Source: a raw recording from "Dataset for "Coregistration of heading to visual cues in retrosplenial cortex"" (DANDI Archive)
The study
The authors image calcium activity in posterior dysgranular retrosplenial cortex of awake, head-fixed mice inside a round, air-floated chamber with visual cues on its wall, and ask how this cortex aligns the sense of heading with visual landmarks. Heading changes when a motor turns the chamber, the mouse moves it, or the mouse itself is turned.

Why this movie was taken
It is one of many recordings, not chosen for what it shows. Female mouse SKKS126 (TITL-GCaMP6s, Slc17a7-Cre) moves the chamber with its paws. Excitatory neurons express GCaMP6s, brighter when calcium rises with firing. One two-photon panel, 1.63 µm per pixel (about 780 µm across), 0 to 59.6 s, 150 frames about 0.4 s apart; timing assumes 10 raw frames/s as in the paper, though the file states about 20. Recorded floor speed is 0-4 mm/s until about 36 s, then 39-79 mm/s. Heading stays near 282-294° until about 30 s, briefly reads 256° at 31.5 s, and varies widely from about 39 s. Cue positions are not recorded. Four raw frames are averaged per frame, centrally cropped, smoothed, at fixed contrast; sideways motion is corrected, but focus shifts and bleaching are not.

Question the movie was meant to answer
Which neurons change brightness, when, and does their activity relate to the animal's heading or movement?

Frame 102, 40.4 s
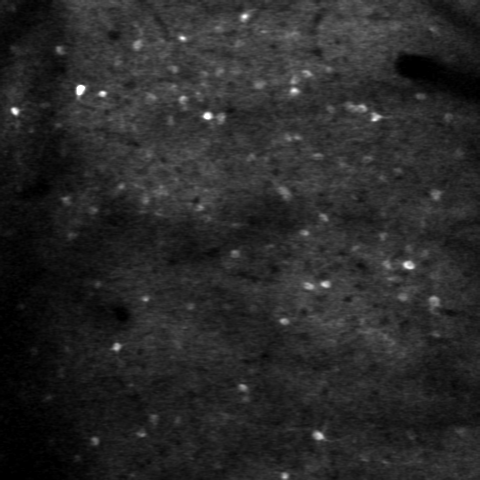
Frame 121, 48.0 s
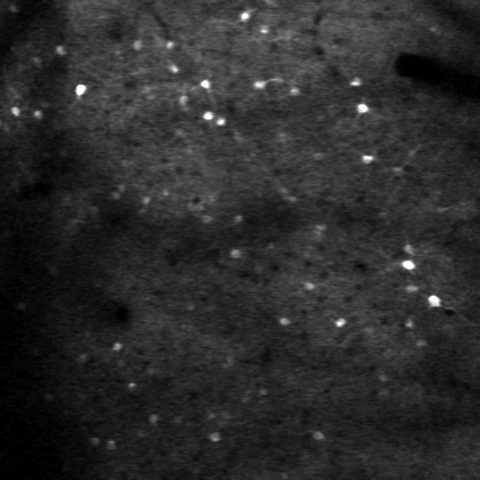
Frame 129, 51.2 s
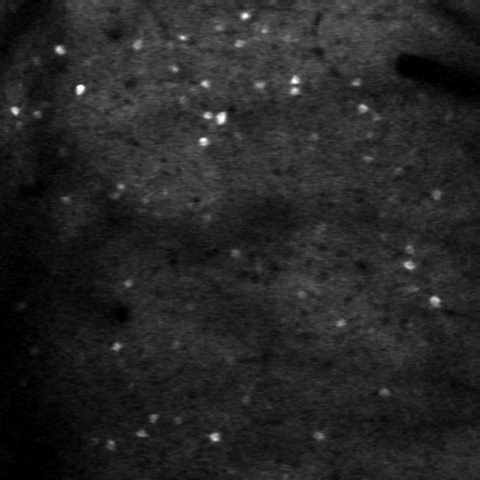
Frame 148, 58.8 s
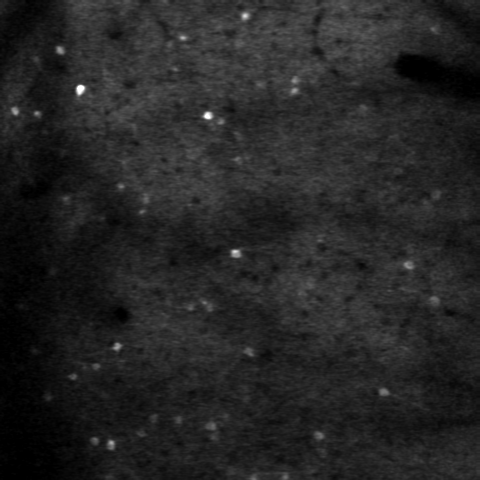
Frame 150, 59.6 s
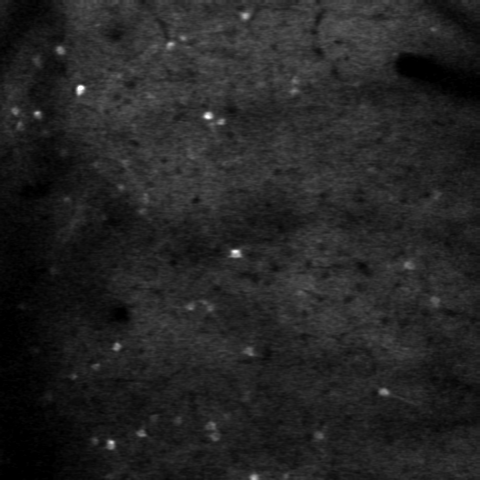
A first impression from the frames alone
Stacked neighbours switch on in opposite orders in different passes and stand out mainly once heading starts to vary. At 38.8 s a soma at the upper position is visible, and by 40.4 s the lower one is the brighter. At 44.0 s the lower one is lit essentially alone. At 49.2 s the lower leads and the upper joins by 50.8 s. At 56.0 s the upper is bright with the lower barely visible, then at 57.6 s the lower is brighter. Neither stands out clearly in the sampled frames before 38 s at about 290°. Known: two cells with neighbouring heading preferences fire in one order when heading sweeps one way and in reverse order when it sweeps back. Inference: the reversals may follow turning direction, which is more specific than the earlier note's two upper-cell activations near 169° and 175°. Only a few passes exist, GCaMP6s is slow, and a small axial movement could favour either of two cells at different depths.

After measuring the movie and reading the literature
Neighbouring neurons swap firing order; turning link unproven
Two neighbouring brain cells in a turning mouse light up in different orders at different moments (upper first in 2 of 3 shared events, lower first in 1), but only 1 of 3 comparisons between those events fits the idea that turning direction sets the order, and heading was sampled too coarsely to settle it.

The tests that would decide this come first. The claim needs the true turning direction at each event, heading tuning curves for both cells, and a depth check. None can be run: heading is given every 1.5 s and 11 of 14 steps after 37.5 s exceed 90°, so direction is aliased; there are three joint events; there is no z-stack.

What is seen is modest. Two somata about 19 µm apart are separately resolved, and each can be bright while the other is dim. In three joint events the upper leads twice (38.8 and 56.0 s) and the lower leads once (already bright from 48.4 s, upper at 50.0 s). The lower is also active alone from about 43 to 49 s. Lags are one frame. The lower cell brightens at 14.4 and 35.2 s, with heading near 290° and almost no movement, so "stand out mainly once heading varies" holds better for the upper cell.

Turning direction fits poorly for this pair. By shortest arc, the lower-first and second upper-first events share a sign (-98°, -150°), so 1 of 3 event comparisons agrees with the idea.

Order changes are not rare: 94 of 201 pairs here, 233 of 532 in another free-turning mouse, and 108 of 162 and 44 of 70 when a motor turns the chamber one way. The last two concern active cells generally; too few tuned cells were found to use as a control.

Several measurements go against my reading. Among pairs as tightly timed as this one, only 15 of 60 here and 5 of 170 in the other mouse switch. Order is more consistent than a time-shift null in both free-turning movies (47% against 73%; 44% against 81%). Order agrees more often between passes of the same turn sign (179/280 against 77/166; 485/849 against 242/550), though sign permutation gives only p = 0.04-0.13. That trend, from aliased signs and non-independent pairs, leaves a population effect possible.

Raw-data handling matters. Four-frame averaging limits order to 0.4 s steps; a 60 s excerpt gives three events; display clipping hides peaks, not onsets; single-plane imaging leaves depth free. Tissue texture changes at 36-41 s, so the first event may involve focus. Later texture dips near both upper-cell jumps, with neuropil brightening, so a brief shift is not excluded, although 15 cells step up and only 1-2 step down.

The nearest work opened is the source paper, which reports heading tuning and pair offsets but, in passages read, no neighbour-order analysis. My inference is ordinary variability between loosely coupled cells, about 70%; the cause is untested, and the claim covers this one pair only.

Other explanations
1) Neighbouring heading preferences, order set by turning direction (about 8% for this pair).
For: the weak population trend above; two of U's three onsets near 136° and 125° on shortest arc.
Against: 1 of 3 pass comparisons fits; D onsets are scattered (285, 48, 10, 137, 178, 299, 264, 162, 84°); order varies with one-way turning.
Untestable here: 11 of 14 heading steps after 37.5 s exceed 90° per 1.5 s, so turning sign is not truly known.
2) Focus or tissue shift (about 12% for the later order change; about 30% as a contributor to pass 1).
For: template change at 36-41 s; local texture dips near both later U jumps.
Against: ratio nearly uncorrelated with the slow proxy; only 1 and 2 cells step down at frames 126 and 141 while 15 and 15 step up; U decays over seconds like calcium.
3) Locomotion or arousal makes the cells active, without heading (about 40% as a part of the best explanation; untested).
For: activity concentrates above 39 mm/s.
Against: D active at 14.4 and 35.2 s at 0-4 mm/s; confounded with focus at 36-41 s.
4) Cross-talk (below 3%): each is bright with the other dim (frames 111, 141).

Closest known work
Nearest opened: PMC10082791 (passages read), the same recordings: heading cells whose mutual offsets are largely kept across contexts, from which direction-dependent order would follow. Differs: no neighbour order or turn split found. What is left as new: only a per-pass order change in one pair, cause unknown.
- PMC10932540 (passages read): RSC head-direction pair offsets loosely kept after cue rotation (circular correlation 0.28; ADn 0.91). Freely moving, tetrodes; not spike order.
- PMC4274931 (passages read): thalamic head-direction tuning differs for clockwise and counterclockwise turns; single cells in rats.
- PMC10060160 (passages read): ADN calcium imaging finds no topographic organisation of preferred direction; different region.
- PMC8851479 (passages read): nearest-neighbour anatomy of MEC cells; different region.
- PMC8823706 (abstract only): RSC angular-head-velocity cells, vestibular inputs dominate.

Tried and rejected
- Finding the pair in the same mouse's motor movie: field overlaps, cells absent.
- Heading-tuned cells as a positive control in the one-way movies: only 1 usable pair per movie (both reverse, 1/1 and 1/1), so uninformative. The one-way result therefore describes active cells in general, not heading cells.
- Close pairs (<60 µm): only 1-16 per movie, no conclusion.
- My first claim that order changes say nothing about turning: withdrawn, because same-sign agreement is weakly higher in both free-turning movies.
- Long-arc heading: leaves the sign of each step free, so cannot be tested.
- Not run: true angular velocity, z-stack check, whole session; data not available here.

